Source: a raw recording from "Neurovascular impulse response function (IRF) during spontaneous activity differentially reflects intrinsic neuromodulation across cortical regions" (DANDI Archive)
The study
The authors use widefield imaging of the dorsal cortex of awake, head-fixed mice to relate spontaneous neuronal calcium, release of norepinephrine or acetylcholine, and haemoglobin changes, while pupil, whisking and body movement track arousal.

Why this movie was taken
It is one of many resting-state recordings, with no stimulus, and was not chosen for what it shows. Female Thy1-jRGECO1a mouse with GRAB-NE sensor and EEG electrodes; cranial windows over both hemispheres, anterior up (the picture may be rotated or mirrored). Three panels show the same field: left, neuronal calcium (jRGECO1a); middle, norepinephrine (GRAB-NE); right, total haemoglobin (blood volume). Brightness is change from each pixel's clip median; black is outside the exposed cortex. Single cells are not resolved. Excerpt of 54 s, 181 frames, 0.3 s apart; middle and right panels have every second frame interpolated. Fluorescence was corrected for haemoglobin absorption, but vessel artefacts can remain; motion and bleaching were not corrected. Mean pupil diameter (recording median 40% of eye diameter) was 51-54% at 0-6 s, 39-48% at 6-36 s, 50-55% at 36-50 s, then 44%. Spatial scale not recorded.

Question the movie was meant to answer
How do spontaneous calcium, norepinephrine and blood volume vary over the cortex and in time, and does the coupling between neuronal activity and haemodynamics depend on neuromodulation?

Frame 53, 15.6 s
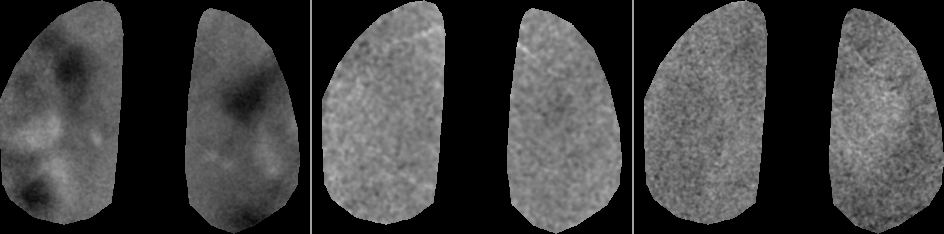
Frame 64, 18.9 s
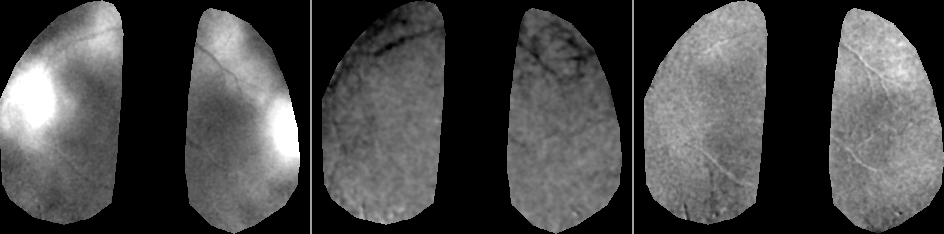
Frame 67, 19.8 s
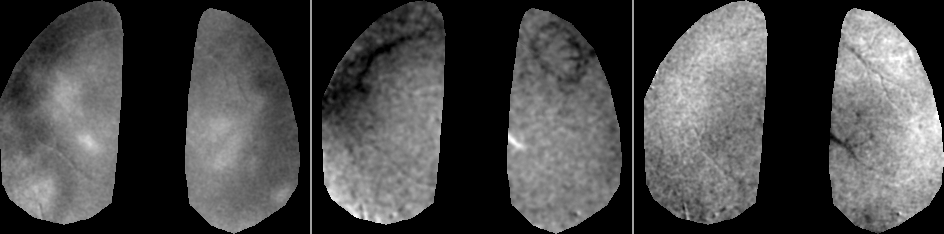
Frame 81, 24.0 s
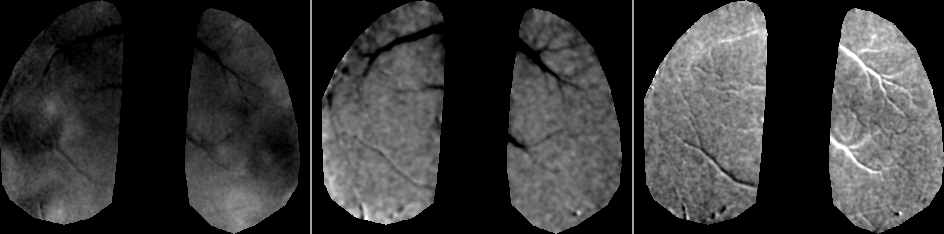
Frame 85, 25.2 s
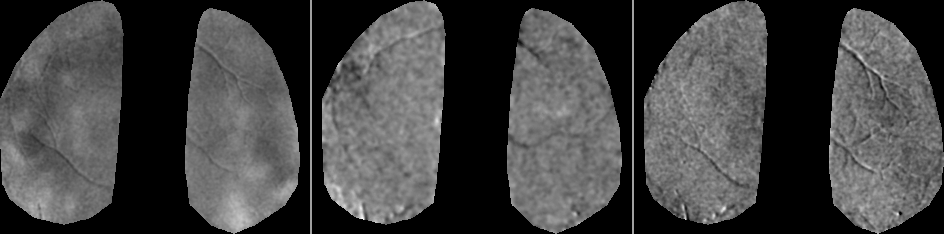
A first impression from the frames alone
Cortex that has just fallen silent becomes the site of the next burst within 0.3-0.6 s. Seen: at 18.3 s lateral cortex of one hemisphere is low beside an active posterior-lateral band. At 18.9 s the same low territory holds the near-saturated burst. My notes record the same order at 40.2-40.5, 45.0-45.3 and 53.1-53.7 s, and posterior-lateral cortex silent at 27.3 s bursts at 27.9 s. Known: cortical and thalamic cells can fire in rebound after inhibition or a down state, and down-to-up transitions can be synchronous. Inference: the local depth of silence may help choose where the next burst ignites, so lows would prime bursts and not only follow them. Alternatives are a wave passing through, or chance in a signal that fluctuates strongly everywhere.

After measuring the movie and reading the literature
Silent cortex is not primed to burst next
A few striking bursts of activity in this awake mouse's cortex did follow a dip in the same spot, but in five recordings from four or fewer mice only 20 of 290 local dips were followed there by a burst within 0.6 s, no more than the roughly 26 expected by chance.

Tests that could not be run come first: there is no EEG trace, and calcium is sampled every 0.3 s, so brief silences are invisible. What can be tested is whether a visible low makes a burst at that site likelier within 0.6 s.

The example is real. Lateral cortex at picture right goes from +1.8% at 18.0 s to -3.2% at 18.6 s (its 1st percentile) and +6.7% at 18.9 s, with almost no matching blood or norepinephrine change. Four of the five named sequences are present. The one at 45.0-45.3 s is not, at the strongest site of either hemisphere, and an equally large burst at 8.7 s has no dip. At 27.3 s the low covered 555 of 644 blocks, so it could not have singled out the later burst site.

The general rule fails. In the main movie 1 of 69 local lows was followed by a burst at the same place, and 6 of 67 bursts had a deep low just before. Sliding lows against bursts in time gives 8.6% and 17.3% by chance. Across five calcium movies the counts are 20 of 290 lows (25.7 expected) and 37 of 347 bursts (61 expected). Burst sites were on average already above their own median 0.6 s earlier. Injected dips show that priming of about 30% of bursts or more would have been detected; 10-20% might not.

Some results point the other way. Low-then-burst pairs are commoner than in spectrum-matched Gaussian surrogates in most movies (main 7.3% against 1.6% of bursts), and in rec_16137890 also than in amplitude-preserving surrogates (P=0.02). In that movie and rec_16137904 lows led to bursts slightly more often than chance (8 of 68 and 10 of 91), not significantly. Abrupt fluctuations may explain the excess; that is inference.

The best account is coincidence in a strong, positively autocorrelated signal, noticed because contrast and excerpted frames make it striking. Median subtraction sets what counts as low, and decimation to 0.3 s makes an intermediate rise or a brief dip invisible; both can exaggerate an apparent jump from silence to burst, and the smoothing does not act in time. A small class of true rebound events remains possible. The nearest known result, rebound after a 125 ms off period evoked by stimulation in awake mice (PMC10328504), neither shows nor excludes it here. The dataset's abstract does not discuss it; the paper could not be read. Seen: a few low-then-burst sequences. Not supported: that silence primes bursts. Untested: any cellular mechanism.

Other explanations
1. Silence primes bursts as a general rule: predicts raised burst probability after lows and lower-than-usual pre-burst calcium. Both fail against time shifts. About 3%.
2. A minority of true rebound events (for example 18.0-18.9 s: burst, low, larger burst): favoured by the excess over surrogates (a-c), and not excluded because my test cannot see priming of fewer than about 20% of bursts. About 10%.
3. Waves or shifting multifocal activity entering a low area: zones appear to shift in frames 91-95 (by eye only). Not measured.
4. Cortex-wide low followed by a local burst: shown at frame 92 (555 of 644 blocks). The field median fell to -3.3% in calcium but stayed within about 0.1 of zero in norepinephrine (% dF/F) and blood (uM), so it is confined to the calcium channel; a dimming of that channel's light alone is not excluded.
5. Haemodynamic artefact: unlikely, as the 9.8% calcium step at 18.6-18.9 s had almost no blood change. The blood panel at frame 64 is partly interpolated, so this is supportive only.

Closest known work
Nearest, opened (passages): PMC10328504. In awake mice, stimulation of deep cortex gives brief excitation, an off period of about 125 ms, then rebound excitation, with a similar thalamic pattern. Same: silence then excitation at one site while awake. Differs: evoked, spikes, faster than 0.3 s sampling. Left as new: nothing established; only the untested possibility of a spontaneous counterpart. PMC10015011 (opened, passages): voltage imaging of awake mouse cortex shows many local source, sink and saddle waves; passages read do not test activity before events. PMC6063730 (opened, passages): PV interneurons in quiet wakefulness show large slow membrane-potential fluctuations correlated with LFP; not about priming. PMC9722264 and PMC8055070 (not opened, abstract openings): bursts alternating with silence; delta waves under anaesthesia.

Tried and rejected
COULD NOT BE RUN: EEG down-state signature, full 10 Hz and 10-minute runs, thalamic or interneuron recording. The clip keeps every third calcium frame, so dips shorter than 0.3 s are missed or aliased. Wave-flow analysis was not attempted.
RUN, NO PRIMING: burst-triggered mean, +0.82 z at -0.3 s and +0.17 z at -0.6 s; lateral cortex alone, 0.048 left and 0.031 right after lows against base 0.086 and 0.081; global signal removed; distant sites at the same times, 20.2% with lows against 9.0% at burst sites.
RUN, MIXED: selection-matched onsets had higher pre-onset percentiles than control in every movie and threshold (0.47-0.79 against 0.41-0.43), but deep lows were slightly above control in some cells: main z>3.3, 13.6% against 11.7% (n=22); other5 z>2.8 and z>3.3, 16% and 22% against about 12% (n=25 and 9); other3 z>2.2, 13.3% against 11.9%. Other5 left lateral cortex was above base (0.106 against 0.089).
WEAK TEST: amplitude-preserving surrogates overshoot low-burst pairing on both sides of time zero in several movies.
NARROWED: my earlier wording, 'four times less likely than average', rests on block-frames that are not independent; it holds only in the main movie (p=0.012) and is expected from autocorrelation, so the claim is now 'no more likely than chance'.

